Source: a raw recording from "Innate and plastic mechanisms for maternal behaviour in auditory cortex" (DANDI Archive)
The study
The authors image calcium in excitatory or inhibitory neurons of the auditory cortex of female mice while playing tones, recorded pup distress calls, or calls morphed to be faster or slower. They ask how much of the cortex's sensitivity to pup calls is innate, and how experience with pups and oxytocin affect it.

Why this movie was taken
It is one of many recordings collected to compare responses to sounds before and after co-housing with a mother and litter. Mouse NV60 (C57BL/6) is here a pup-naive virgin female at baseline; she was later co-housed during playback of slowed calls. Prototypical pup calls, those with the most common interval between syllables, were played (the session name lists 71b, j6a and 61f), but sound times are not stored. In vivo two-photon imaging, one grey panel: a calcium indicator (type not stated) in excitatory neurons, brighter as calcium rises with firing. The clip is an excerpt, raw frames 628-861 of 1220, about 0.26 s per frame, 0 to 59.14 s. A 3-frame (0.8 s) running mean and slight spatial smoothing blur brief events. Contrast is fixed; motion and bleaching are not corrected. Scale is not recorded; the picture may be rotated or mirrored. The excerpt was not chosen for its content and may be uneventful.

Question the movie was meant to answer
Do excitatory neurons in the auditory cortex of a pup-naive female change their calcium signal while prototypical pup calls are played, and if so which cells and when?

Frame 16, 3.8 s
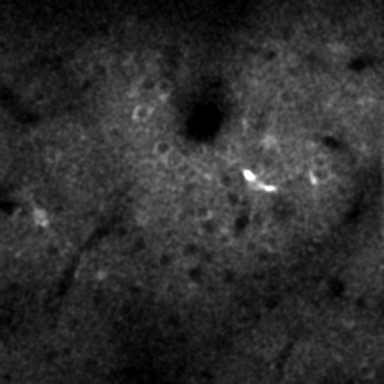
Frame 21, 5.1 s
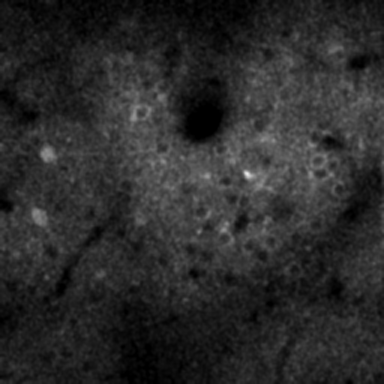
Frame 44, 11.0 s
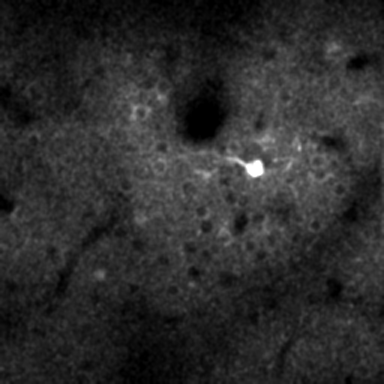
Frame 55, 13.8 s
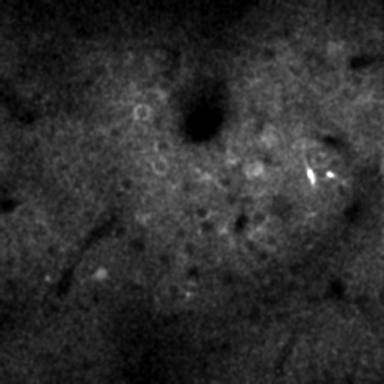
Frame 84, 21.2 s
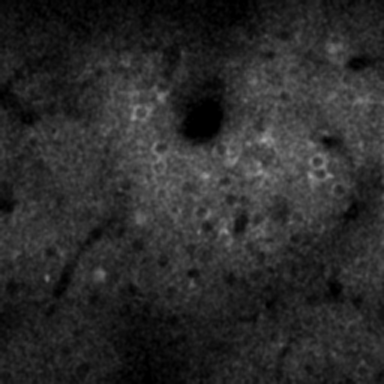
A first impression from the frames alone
The six rhythmic events differ in membership in an order that could repeat every three events, matching the three listed calls. Seen: events 1, 3, 4 and 6 (about 4, 24.5, 34.7 and 55 s) include the field-edge soma and a clear kinked-dendrite rise. Events 2 and 5 (about 14.3 and 44.8 s) lack that soma, have a weak dendrite, and contain the strongest flares of the elongated process. The two exceptions are three events, or about 30.6 s, apart. The session name lists three calls (71b, j6a, 61f). Inference: if these cycle in fixed order, the second position would be one call that drives a different subset, so these processes would carry call identity rather than only call presence. At 10.2 s spacing the full recording would hold about 30 events, which would suit ten cycles of three. The evidence is weak: two exceptions placed at random among six fall three apart in 3 of 15 arrangements. The elongated process also appears at events 1 and 6, so it does not follow a strict cycle, and depth drift affects event 5.

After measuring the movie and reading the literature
One dendrite's flares may repeat every third sound
In one mouse with no pup experience, a single dendrite in auditory cortex flared on a 10-second beat with strengths that matched three events apart, as if three pup calls were played in rotation, but six clipped events and no sound log cannot show that it tells calls apart.

Whether a cortical dendrite tells one pup call from another cannot be decided here, because the sound log that would test it is missing and only six events are available.

What is seen is firm. A soma and a kinked dendrite brighten on a 10.24 s beat, strongly at events 1, 4 and 6, less at 3, and hardly at 2 and 5, where an elongated process is brightest. Forty frames is the best period in 4 of 4 ROIs.

The claimed three-event order narrows to one structure. In the distal dendrite, matching each event with the one three later is the best of 15 pairings in 60 of 60 analysis variants. The soma ranks fourth in all 60, and the process is first in one. The dendrite's rise times also pair best three apart, but the rises at events 2 and 5 are tiny.

Several measurements go against the reading. The dendrite is clipped by the display at events 1 and 4, which makes those two look more alike than they may be. Event 5 coincides with movement. Structures outside the named ones do not follow the order beyond chance: 3 of 23, with 1.5 expected, or 0 of 32 by trace shape. The best possible p is 1/15, for structures picked because of the pattern.

A second recording of the same field leans the same way for the dendrite, whose two largest events are again three apart, ranking first or second in 58 of 60 variants. The soma's order does not hold there, nor does the process's. The first event there starts early and near the clip edge. Tempo-morphed calls evoke almost nothing in these structures. Two other mice are uninformative.

The running mean and spatial smoothing cannot create a 30-second order. The contrast ceiling can inflate it, and the six-event excerpt can let chance imitate it.

I put a three-call rotation driving this dendrite at 45%, against 40% for chance in sparse, variable responses, which are described in print. Sound as the cause, the call order and call identity are all inferred. The nearest paper opened found rat cortical units selective for some of eight calls, while a mouse study found similar responses to all pup calls tested. What would be new is such a preference in a dendrite of a pup-naive female. The source paper could not be opened. The log, or the other 986 frames, would decide.

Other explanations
1. Sparse, variable responses to any pup call, with a chance three-event match in one structure picked for it. For: 6 events, few structures, no spread to others (3 of 23 against 1.5 expected), two exceptions fall three apart in 3 of 15 arrangements; variable ensembles to repeats of one sound are in print. Against: graded match stable across variants, and a second recording leaning the same way. About 40%.
2. Call identity matters but the order is random and looks cyclic by chance. About 10%.
3. Motion or focus removes responses at events 2 and 5. Event 5 possible; event 2 shows no dip and the process brightens at both. Under 5% as a full account.
4. Display clipping and light from the bright central soma create the match. Clipping equalises events 1 and 4 but cannot make events 2 and 5 small. The central soma is decaying at event 2 and affects the proximal ROI most. Contributes; not a full account.

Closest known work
Nearest opened: PMC4073926 (passages), awake rat A1 units respond to only some of 8 vocalisations. Same: selectivity within one kind of call. Differs: rat social calls of males, electrodes, known stimuli. Left as new, if real: a dendrite in a pup-naive female mouse differing among prototypical pup calls.
PMC5830453 (opened, passages): mouse A1 neurons responded similarly to all pup calls tested; would be a contrary result.
PMC11538960 (opened, passages): two-photon, young anaesthetised mice, cells mostly selective for one stimulus; male calls.
PMC12685297 (opened, passages): repeats of one sound activate different ensembles; supports the main rival.
PMC3403242 (opened in full): spike-train distances between calls in virgins and mothers; figure compares pup with adult calls.
PMC13321355 and PMC8387235 (opened, passages): passages read do not address differences among prototype calls.
PMC7677212 (source): tried, not available.

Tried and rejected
- Population event correlation: lag-3 mean 0.58 against 0.35 and 0.42, but rank 4/15.
- Automatic ROIs with best autocorrelation lag near 120: 11 of 38 against 1.3 expected. Not relied on: ROIs share structures and chance event pairs, and segment pairing ranked 2-3/15 outside the named structures.
- rec_15981144 population rank 1/15 fell to 4-7/15 with other windows.
- Soma replicate rank 2/15 was a window choice; 5-6/15 in most variants.
- Four-ROI and three-ROI vectors: rank 1 in 45 and 2 in 15 of 60 variants for soma, dendrite and process; they are not independent tests.
- Latency in rec_15981144: most responses too small.
- The reader's 75.5 s prediction lies outside the frames.
- Processing: the 3-frame running mean blurs onset by under a second and cannot create a 30.7 s order; the fixed contrast ceiling does inflate the match of the largest events; the excerpt limits the test to six events, so a chance order in it could vanish in the full recording. No projection was used.

